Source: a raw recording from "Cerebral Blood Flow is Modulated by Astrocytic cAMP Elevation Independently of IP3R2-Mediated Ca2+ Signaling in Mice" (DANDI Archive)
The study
The authors express bPAC, a bacterial enzyme that makes cAMP under blue light, in mouse cortical astrocytes by AAV. They ask whether a rise in astrocyte cAMP changes vessel diameter, and whether this needs calcium release through the IP3 receptor type 2 (IP3R2).

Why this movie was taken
It is one of many recordings; wild-type mice, other knockouts and startle sessions serve as comparisons. This one is an awake male IP3R2 knockout, 14 weeks old, given one blue-light pulse at 14.2 to 15.2 s. Somatosensory cortex is seen from above with a one-photon macroscope. Left: fluorescence of a red astrocyte calcium indicator (brighter when calcium rises); vessels are dark, single cells are not resolved. Right: smoothed brightness change from the first 14 s (mid-grey none, white +20%, black -20%). The even flash during the pulse is blue light leaking into the camera. Blood volume, movement and bleaching also change brightness; none is corrected. The clip is an excerpt (raw frames 255-704 of 1600), three averaged per frame, about 0.6 s apart, 0 to 89.4 s. Scale not recorded; the view may be rotated or mirrored.

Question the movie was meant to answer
Without IP3R2, does the astrocyte calcium signal or the appearance of the vessels change after the light pulse, and if so when, where and in which direction?

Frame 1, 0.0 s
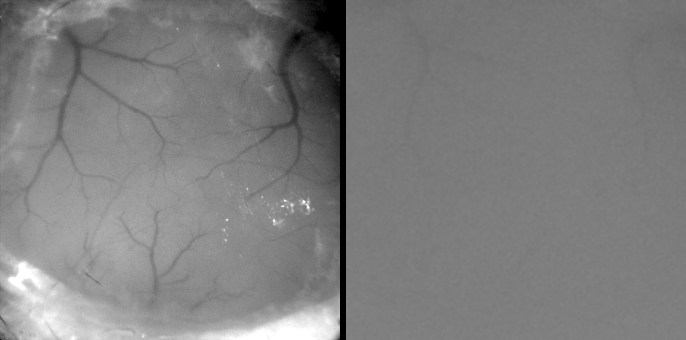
The astrocytes of this cortex are at rest, several seconds before the light pulse. Their fine processes fill the tissue and wrap vessels with endfeet, so the red calcium indicator lights the cortex as one continuous sheet. Blood absorbs that light, so the branching surface vessels stand out dark: two thick trunks enter from one edge and split into finer branches, and a smaller tree rises from the opposite side. Whether each is artery or vein cannot be told here.

Astrocytes normally release stored calcium mainly through IP3R2, downstream of Gq-coupled receptors such as those for noradrenaline. This mouse lacks that channel. Blue light will make bPAC produce cAMP inside astrocytes, testing whether cAMP can still alter calcium or vessel tone by another route. Vessel calibre itself is set by mural cells: smooth muscle and pericytes.

For now the brightness map is almost uniformly at baseline, so no calcium wave is under way. The large trunks are very slightly darker than their 14 s average, probably from marginally more blood or wider lumens in this awake animal, though slight brain movement could do the same. The bright specks beside one vessel branch may be strongly labelled cells or indicator aggregates; they cannot be identified at this resolution.

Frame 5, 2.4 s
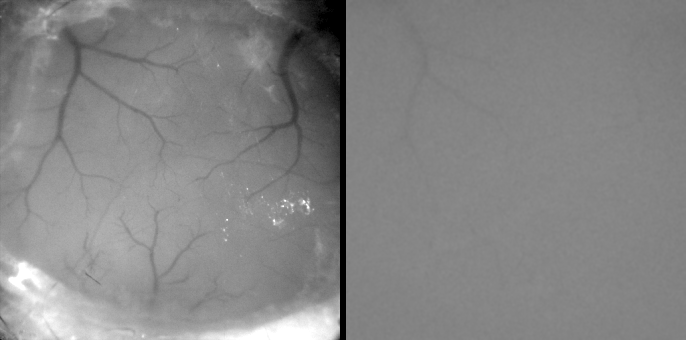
One surface vessel tree is taking on slightly more blood-related darkness about 12 s before any blue light, so bPAC cannot be involved. From about 1.2 s the first trunk and its long diagonal branch darken step by step, until at 2.4 s the trunk has gone from roughly 0.4 to 0.7% darker than the tissue beside it. The second trunk and the small opposite tree hardly change, staying about 0.2% darker. The darkening forms single lines rather than paired bright and dark edges, and the brain shows no detectable sideways shift, so lateral movement is unlikely.

The smooth muscle of this tree may be relaxing slightly, as in spontaneous vasomotion, which in awake cortex cycles over roughly ten seconds; that would favour an artery but does not prove it. A change of a fraction of a percent could equally be a passing pressure or pulse effect.

The tissue between vessels brightens by about 1.5%, from just below to just above its average, broadly and without a wavefront. A small shared calcium rise, less capillary blood or lamp drift could each explain it. Later responses must exceed this resting fluctuation.

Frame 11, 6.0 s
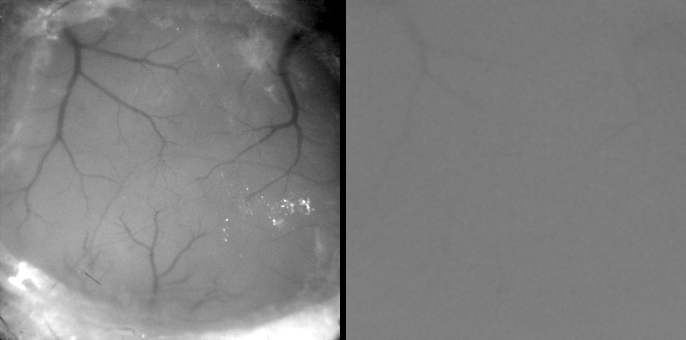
The cortex is still at rest, with no calcium event and no sustained vessel change. The surface vessel trees now fluctuate together: both trunks and, more faintly, the smaller opposite tree darken at 3.0 to 3.6 s, nearly vanish from the brightness map by 4.8 s, then return weakly at 5.4 to 6.0 s.

This weakens vasomotion confined to the first tree as an explanation. Smooth muscle usually changes arterial calibre over several seconds, whereas these shifts come and go within a second or two in all the trees. Undersampled heartbeat or breathing probably contributes, through pulsing blood volume or slight up-and-down brain movement.

The astrocyte sheet swings with the same rhythm: about 0.8% above average at 2.4 s, 0.5% below at 3.6 s, 0.6% above at 4.8 s and 0.7% below at 6.0 s, without a wavefront. Tissue is dim at 3.6 and 6.0 s while the vessels are dark, as expected if blood absorbs light from both. The earlier brightening therefore gives no good evidence of a shared calcium rise. Swings of a percent or so are the resting background against which the bPAC response must be judged.

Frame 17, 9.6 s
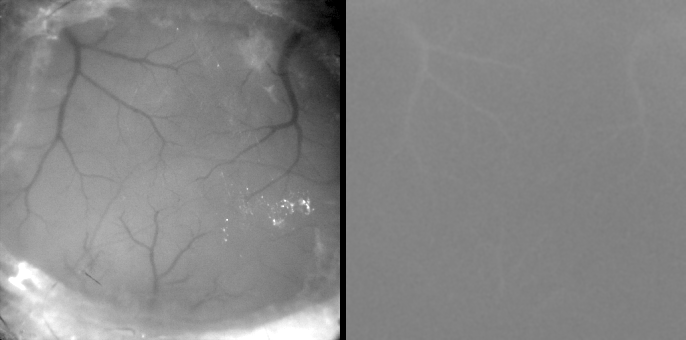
The surface vessels are losing a little blood-related darkness, slowly and in all three trees, still about 5 s before the light pulse. The first trunk's dark trace fades by 7.2 s. From 7.8 s the trunk turns brighter than average, beginning near its entry, with its long branches following by 9.0 to 9.6 s; the second trunk joins at about 9.0 s and the smaller opposite tree faintly at 9.6 s.

This steady drift over more than 2 s is not the fast flicker I described at 6.0 s, so slow vasomotion is plausible again, now shared rather than confined to one tree. Smooth muscle may be constricting slightly, or blood volume falling with arousal or posture. A slow brain shift remains possible, because the tissue near the trunks' entry edge brightens first too. The apparent spread may only reflect thick vessels becoming detectable first.

The astrocyte sheet rises by roughly 1%, without a wavefront, which less blood absorption could explain without calcium.

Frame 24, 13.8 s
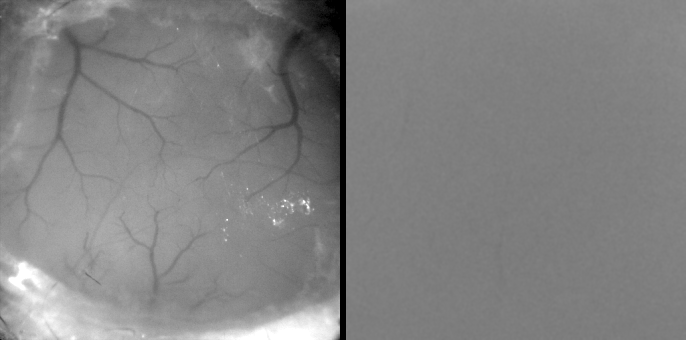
The cortex reaches the light pulse, 0.4 s away, with vessels and astrocyte sheet back at their resting average. The route there was not smooth. The lighter traces along both large trunks last through 10.2 s, nearly vanish by 10.8 s as the sheet dims by almost 2%, are back by 12.0 to 12.6 s, fade at 13.2 s and are gone at 13.8 s, with at most a hint of darkening in short vessel segments.

A loss within 0.6 s in both trunks at once is faster than smooth muscle normally changes calibre, so the steady constriction I considered at 9.6 s is less convincing as the whole explanation. More likely, breathing or a small body movement briefly alters blood pressure and volume on top of a slow drift. The first tree's vessels do look about 1 to 2% narrower than in the first seconds, so slight vasomotion may still contribute. The tissue near the trunks' entry stays slightly brighter at 10.8 s while the rest dims, so the change is not perfectly shared.

No calcium wavefront has appeared. A bPAC effect would therefore have to be larger, or last longer, than these swings.

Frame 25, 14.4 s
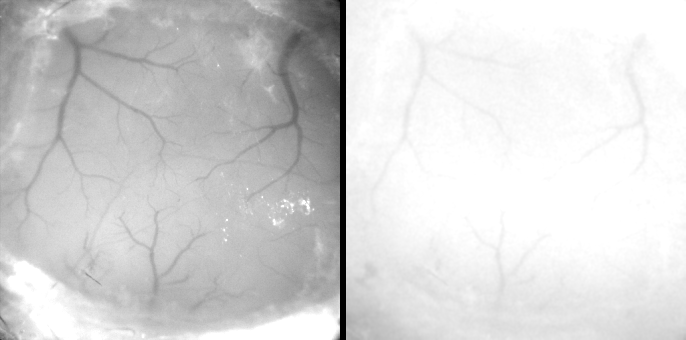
The astrocytes are now under blue light, so bPAC should be converting their ATP into cAMP. In other work this enzyme's blue-light-sensing flavin domain switches it on within seconds or less; nothing here reports cAMP directly. Astrocyte calcium cannot be read at this moment: the whole field jumps to near or beyond the +20% limit within one frame, with no wavefront, as leaked blue light would do and a calcium wave would not.

The vessels of all three trees brighten less than the tissue around them. This is not evidence of dilation, since their branching and width look unchanged in the fluorescence view. Haemoglobin absorbs blue light more strongly than red, so the vessels probably return less of the added light. A uniform haze would instead give dark vessels the larger percentage rise, so much of the leak has probably passed through or scattered from the tissue. Any real response must be judged once the light is off.

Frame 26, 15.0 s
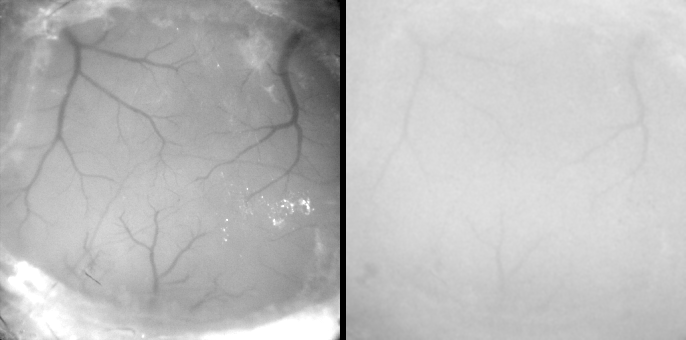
The blue-light pulse is ending, but bPAC probably keeps making cAMP: in other work its light-activated state takes seconds to tens of seconds to decay in the dark, and phosphodiesterases then clear the cAMP. Astrocyte calcium still cannot be read. The cortex falls back to roughly 13% above baseline, everywhere at once and without a wavefront. This frame averages raw images from both sides of the light's end at 15.2 s, so a partial share of the leak explains the drop. The remaining brightness is still greatest in the same broad area of tissue, which also fits leaked light rather than a calcium signal.

The vessels remain slightly darker than the surrounding tissue, most clearly in the second trunk and its branches. Their finer branches now show farther out mainly because the map is less saturated; vessel width and branching look unchanged in the fluorescence view. Neither dilation nor constriction can be claimed yet.

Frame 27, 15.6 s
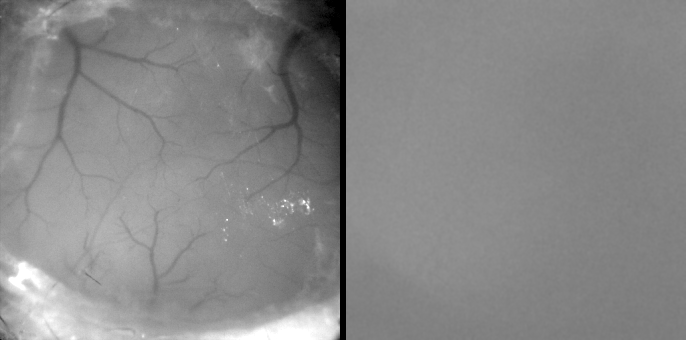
The astrocytes have just come out of the light and their calcium can be read again: no large, immediate calcium rise has followed the pulse, but the tissue does not return quite to rest. The cortex falls within one frame from about 13% above baseline to 1.4% on average. The remainder is uneven: about 2.5% around the first trunk's lower branches, more than twice the resting swings there, about 1.5% mid-window and only 0.4% beside the second trunk. It has no wavefront, and its pattern does not match that of the leaked light.

A small calcium rise where bPAC or its light is strongest would look like this. So could the indicator itself: some red indicators brighten briefly after blue light without any calcium change (R-GECO1, PMC3586699), so this excess should not yet be credited to bPAC.

The dark vessel traces vanish from all three trees together with the light. This supports their being an optical effect of the leak, since smooth muscle could not reset calibre that fast.

cAMP is probably still high inside the astrocytes, where it can activate PKA and Epac. Any effect on calcium or vessel tone through these slower steps may take seconds more to appear.

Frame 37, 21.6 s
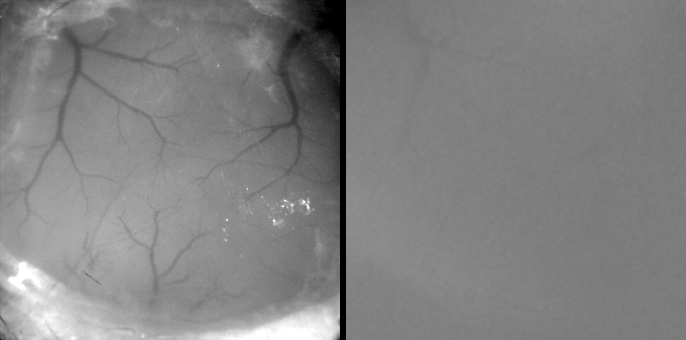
The astrocyte sheet now shows a small, regional brightening after the pulse that exceeds its resting swings, with no wavefront. Around the first trunk's lower branches it reaches about 4% above baseline by 16.8 s, stays at 3.5 to nearly 5% through 20.4 s, then falls to about 1% by 21.6 s. Mid-window gains about 2% and the tissue beside the second trunk about 1%; both are slightly below baseline by 21.6 s. The adjoining bright rim gains far less and the far rim nothing, so lamp drift fits poorly.

Less blood does not easily explain the plateau, because the first trunk is slightly darker than its surroundings at 16.8 to 18.0 s while the tissue is bright. Photoactivated indicator should be brightest at once and then fade; in purified R-GECO1 its half-life is under a second (PMC3586699), though this indicator may differ. A modest calcium rise is therefore probably part of the signal. Other IP3R2-knockout astrocytes keep local calcium signals that do not need IP3 receptors (PMC4228853).

The vessels add fast swings: all three trees pale at 19.2 to 19.8 s, the second trunk and opposite tree stay pale at 20.4 s, and the first trunk is dark again by 21.0 to 21.6 s. That is no sustained calibre change so far.

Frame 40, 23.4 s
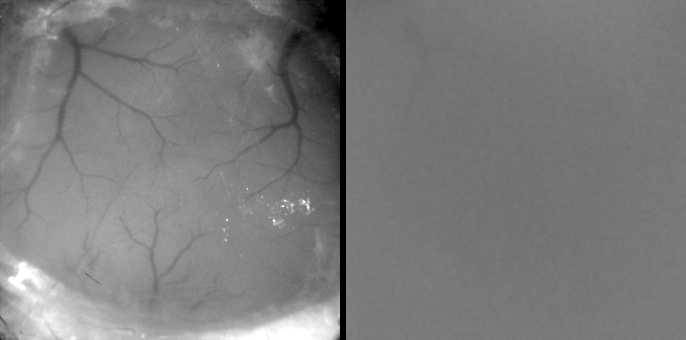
The cortex keeps losing its post-pulse excess and passes below baseline, about 7 to 8 s after the pulse. The astrocyte sheet averages 0.7% below baseline at 22.2 s and 1.6% below at 23.4 s, continuing a steady fall that began just after 20.4 s. The region by the first trunk's lower branches, the brightest during the excess, is the last to cross, at about 22 to 23 s; mid-window is lowest, nearly 2% below. The fall therefore probably combines the end of the earlier brightening with a new dimming.

Dilating arterioles or fuller capillaries could dim the tissue by adding light-absorbing blood, and lower resting astrocyte calcium could too; brightness alone cannot separate them. Ordinary bleaching is less likely, because the sheet showed no such loss in the 14 s before the pulse.

The first trunk keeps a faint dark trace through 22.8 s, mostly lost by 23.4 s except near its entry, while the other trees show none clearly. The field is now about twice as far below baseline as in the pre-pulse dip at 10.8 s, but only persistence or growth would set it apart from the resting swings.

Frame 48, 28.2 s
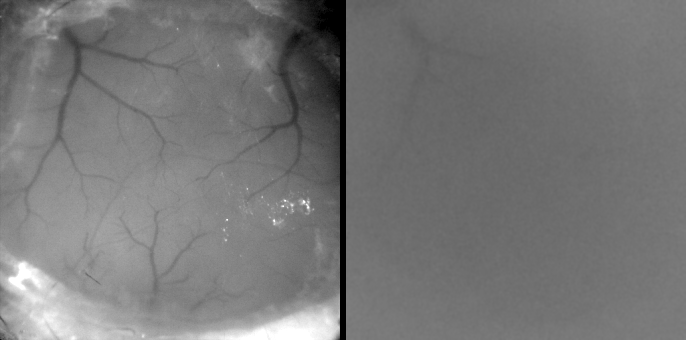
The cortex keeps dimming, and the first vessel tree now appears slightly wider as well as darker, about 9 to 13 s after the pulse. The astrocyte sheet recovers slightly at 24.6 to 25.2 s, then sinks to roughly 3% below baseline by 28.2 s, deepest mid-window and around the first trunk, without a wavefront. This is several times deeper than the 10.8 s dip and longer.

The vessels do not change together. All three trees show faint light traces at 24.0 s; from 25.8 s the first trunk darkens, with a pause at 26.4 to 27.0 s, and by 27.6 s it and its near branches are clearly dark. The second trunk and opposite tree are still faintly light at 26.4 s and show no clear darkening later. Averaged over 24.0 to 28.2 s, the first tree's trunk and upper branches look about 4% wider than before the pulse, beyond their resting variation of 1 to 2%; the second trunk does not widen.

Modest dilation of the first tree, with more blood in tissue capillaries, is probable. It could follow astrocyte cAMP through an IP3R2-independent route, but spontaneous vasomotion remains possible, and lower astrocyte calcium may contribute to the dimming.

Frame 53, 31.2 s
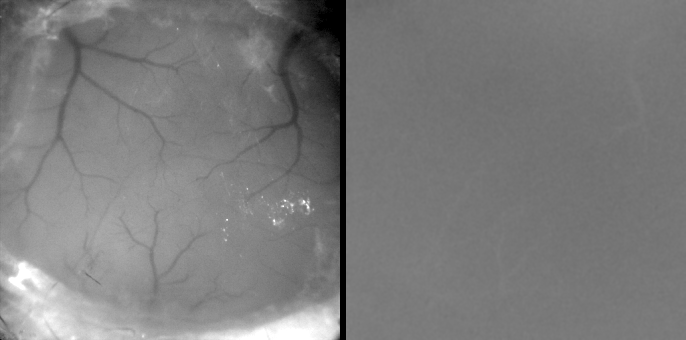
The first vessel tree loses its extra blood-related darkness about 14 to 15 s after the pulse, yet it stays slightly wider and the astrocyte sheet stays dim. Its dark trace weakens through 29.4 s and is essentially gone by 30.0 s. Across 28.8 to 31.2 s the trunk and upper branches still average about 3% wider than before the pulse, though narrower after 30.0 s than at 28.8 s. The fast darkening and the slow widening are therefore partly separate: the trace swings with pressure, breathing or blood filling, while the small dilation I called probable at 28.2 s persists.

The other vessels lean the opposite way. The small opposite tree is faintly lighter than the tissue from about 28.8 to 29.4 s, and the second trunk and a fine diagonal vessel are so by 31.2 s. Neither tree changes width measurably, so constriction is not supported; these vessels may simply be dimming less than their surroundings.

The tissue recovers only to about 1.5 to 2% below baseline, mainly on the first trunk's side and without a wavefront. Because this dimming outlasts the trunk's darkening, that trace alone cannot explain it. Fuller capillaries or lower astrocyte calcium remain possible.

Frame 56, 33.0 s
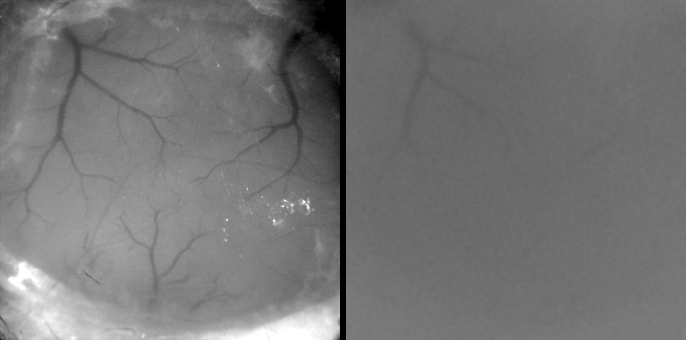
The first vessel tree darkens again about 17 to 18 s after the pulse, and the astrocyte sheet dims with it. The trunk shows a faint dark trace at 31.8 s. By 32.4 s its long branches have joined, and the trace persists at 33.0 s, while the tissue sinks to roughly 3% below baseline, deepest mid-window and without a wavefront. The other trees shift the same way by a smaller amount: the second trunk loses its light trace, and the opposite tree turns from faintly light to faintly dark.

The first tree remains about 3% wider than before the pulse but does not widen further as it darkens. The shared darkening within about 1 s is also too fast for smooth-muscle relaxation, so it is more likely a brief rise in blood volume or pressure from breathing or body movement, seen in vessels and tissue alike.

These fast swings ride on a slower change, a slightly wider first tree and dimmer tissue. That could be gradual blood filling, possibly promoted by astrocyte cAMP without IP3R2, though lower astrocyte calcium could contribute to the dimming. No calcium rise is visible.

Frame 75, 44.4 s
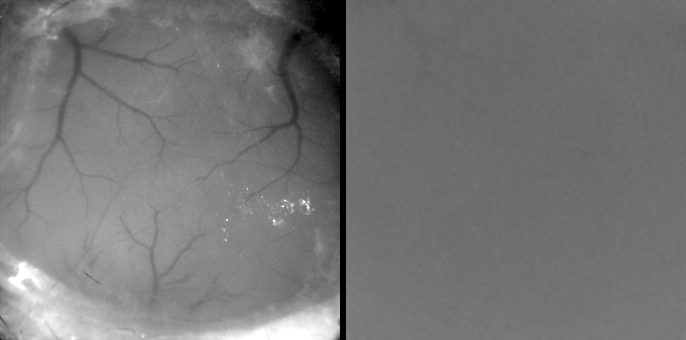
The cortex settles into a dim plateau about 18 to 29 s after the pulse, while the first vessel tree stays slightly dilated and keeps fluctuating on top of that. The astrocyte sheet stays roughly 3% below baseline, without a wavefront or calcium rise, and no longer deepens.

The first tree's trunk and upper branches average about 4% wider than before the pulse across 33.6 to 44.4 s, while the second and opposite trees are unchanged. Their width would have changed too if a general loss of focus were responsible. The likeliest reading is a small, lasting relaxation of this tree's smooth muscle, favouring an artery.

The faster swings are different. The dark trace is nearly gone at 34.2 to 34.8 s, when fine light lines mark its lower trunk and the opposite tree. It is clear again at 36.6 s, thins by 40.8 s, returns moderately at 42.6 s and is faint at 44.4 s. These reversals take a second or two, so breathing, pressure or body movement probably drives them.

Fuller capillaries fed by a slightly dilated artery could dim the tissue; lower resting astrocyte calcium could too. Bleaching fits poorly, because the plateau is flat. Any link to cAMP remains unproven.

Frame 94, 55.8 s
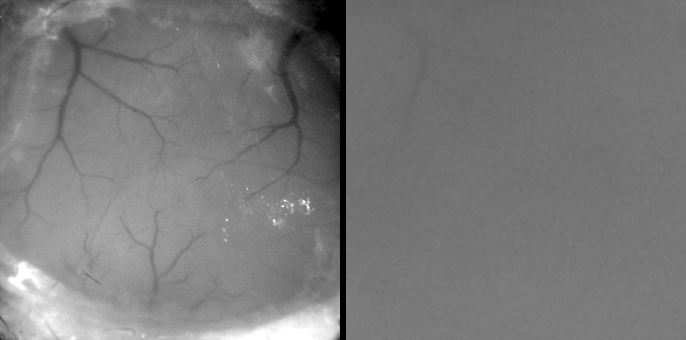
The first vessel tree begins to lose its small dilation about 30 to 41 s after the pulse, while the cortex stays on its dim plateau. Its trunk and upper branches average about 2.4% wider than before the pulse across 45.0 to 55.8 s, down from 4%. Smooth muscle regaining tone over tens of seconds would explain this; falling cAMP could contribute, but nothing here reports it.

The astrocyte sheet averages 2.8% below baseline in the first half of this interval and 2.3% in the second, without a wavefront. A gain of half a percent is smaller than the resting swings, so it is weak evidence of recovery and does not by itself decide between draining capillaries, astrocyte calcium returning toward rest, or chance.

The first trunk is dark at 45.6 to 46.2 s, faint by 50.4 to 52.2 s, nearly clear at 51.0 s, and dark again at 54.6 to 55.8 s. The second trunk and opposite tree weakly follow the same rhythm, both turning faintly light at 51.0 s, so a shared pressure or movement-related fluctuation is probable. No calcium rise is visible.

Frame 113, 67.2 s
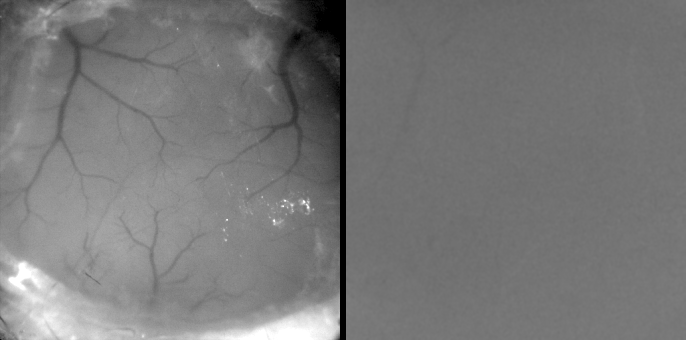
The cortex shows two brief, shared losses of vessel darkness, about 45 and 50 s after the pulse, most likely from movement or a pressure change rather than a late bPAC response. The first tree and the opposite tree turn faintly pale at 59.4 s as the astrocyte sheet rises to 1.3% below baseline at 60.0 s; the trunk is dark again by 60.6 s. In a stronger episode, all three trees are nearly invisible in the brightness map at 63.6 s, stand out as light lines along trunks and branches at 65.4 to 66.0 s, and have almost lost them by 67.2 s, when the first trunk is faintly dark again.

Smooth muscle would not normally constrict and relax every tree that quickly. The pale vessels keep their width, whereas defocus strong enough to pale them this much would widen them visibly. They more likely hold less blood or are briefly flattened.

The astrocyte sheet rises with the light traces, from about 3% below baseline at 63.6 s to 1% below at 66.0 s, and returns to 2% by 67.2 s, without a wavefront. Less blood in tissue would do this without calcium. The first tree's small widening keeps fading, now about 1 to 1.5%, within its resting variation.

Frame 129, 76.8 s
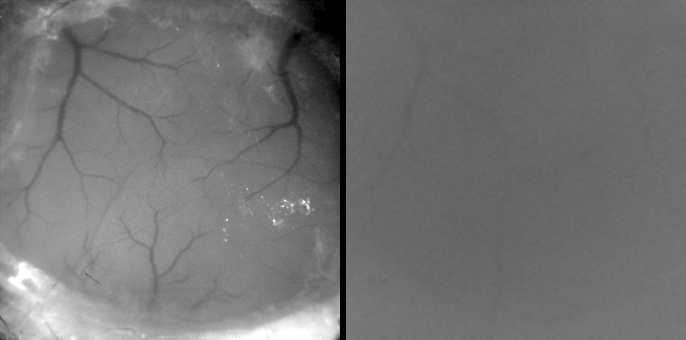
All three vessel trees lose blood-related darkness together twice more, about 56 and 59 s after the pulse, each time about as strongly as at 65.4 s. The first tree is faintly dark at 69.0 to 69.6 s. Light lines appear on it at 70.2 s, mark all three trees at 70.8 to 71.4 s, almost disappear at 72.6 s, return just as strongly at 73.8 to 74.4 s and persist at 75.0 s. By 76.8 s the first trunk and its diagonal branch are dark again.

Each paling develops within about a second and reverses within one to three, so it is too fast for vessel tone alone and resembles the movement or pressure change I favoured at 67.2 s, now repeated. Bouts of body movement with an arousal-linked fall in blood volume could do this. At 73.2 to 73.8 s tissue brightens around both trunks' entries while mid-window stays dim, so the brain may also press or tilt against the window.

The astrocyte sheet follows, rising from 3 to about 1.6% below baseline in each episode, with a dip to 2.4% between, then falling to nearly 4% below at 76.8 s, without a wavefront. The first tree's average width is back within its resting range. This late, reversible episode is weak evidence for bPAC action, and no calcium rise is evident.

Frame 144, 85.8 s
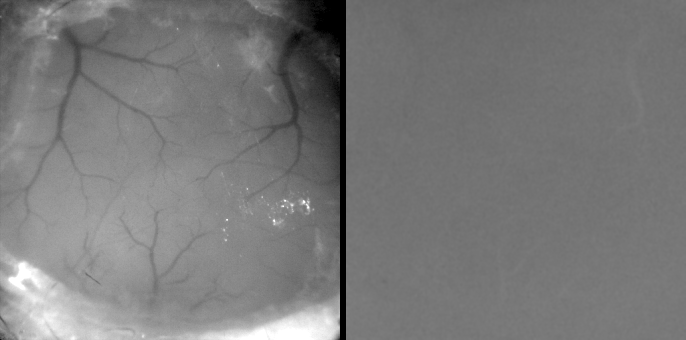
The first vessel tree keeps gaining and losing blood-related darkness, and about 70 s after the pulse all three trees briefly turn paler together. The first trunk's dark trace weakens by 78.0 s, is hardly visible at 78.6 to 81.6 s and returns faintly at 82.2 to 83.4 s. At 84.6 to 85.2 s light lines mark both trunks, their branches and the small opposite tree. By 85.8 s the first trunk has already lost its light line, while the second trunk and opposite tree still keep theirs.

The paling is therefore shared and only its ending is uneven. It resembles the earlier quick episodes, develops within about a second and is more likely a pressure or movement effect than constriction of two trees. The first tree's width stays within its resting variation.

The astrocyte sheet rises from nearly 4% to roughly 3% below baseline by 82.8 s, dips again at 84.0 s, then reaches about 2% below at 85.8 s, broadly and without a wavefront. The last rise accompanies the pale vessels, so less blood in the tissue could explain it. It is not evidence of a late calcium rise or of recovery as cAMP falls.

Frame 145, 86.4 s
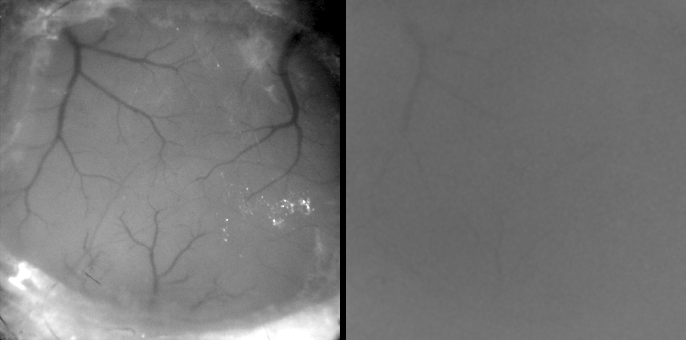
All three vessel trees shift toward darker within about 0.6 s, roughly 71 s after the pulse, most likely because of pulse, breathing or body movement rather than a change in vessel tone. The first trunk and its diagonal branches darken again. The small opposite tree flips from faintly light to faintly dark, while the second trunk loses its light line and one of its branches turns slightly dark. Smooth muscle would not normally widen these vessels that fast, and the first tree is no wider than in the preceding seconds.

The astrocyte sheet drops with them, from about 2% to between 3 and 4% below baseline, without a wavefront and somewhat more between the first tree's lower branches and the opposite tree. A brief rise in blood volume would darken vessels and tissue together and is the simplest reading. The drop stays within the swings already seen, so it points to neither a late calcium change nor a bPAC-driven dilation.

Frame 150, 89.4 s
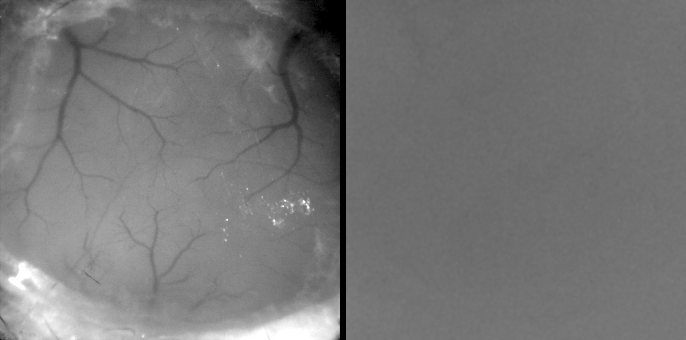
The first vessel tree gives up its extra blood-related darkness once more, and the recording ends about 74 s after the pulse with vessels near their resting appearance and width. The small opposite tree and the first trunk keep their dark traces at 87.0 s, lose most of them by 87.6 s and are clear by 88.2 s. A faint light segment at 88.8 s and a hint of darkness near the trunk's entry at 89.4 s are only flicker. Reversal within about 2 s supports the pulse, breathing or movement explanation given at 86.4 s.

The astrocyte sheet recovers from nearly 4% to roughly 2.5% below baseline, without a wavefront. Three changes outlasted the fast swings. A regional brightening of 4 to 5% near the first trunk's lower branches ended by about 22 s and probably includes some calcium. The first tree looked 3 to 4% wider at about 24 to 44 s and then slowly narrowed. The tissue fell about 3% below baseline by 28 s and has stayed there. A flat baseline before the pulse and a flat plateau afterwards argue against ordinary bleaching; more capillary blood or lower astrocyte calcium remain, and this single trial cannot assign any of it to cAMP.

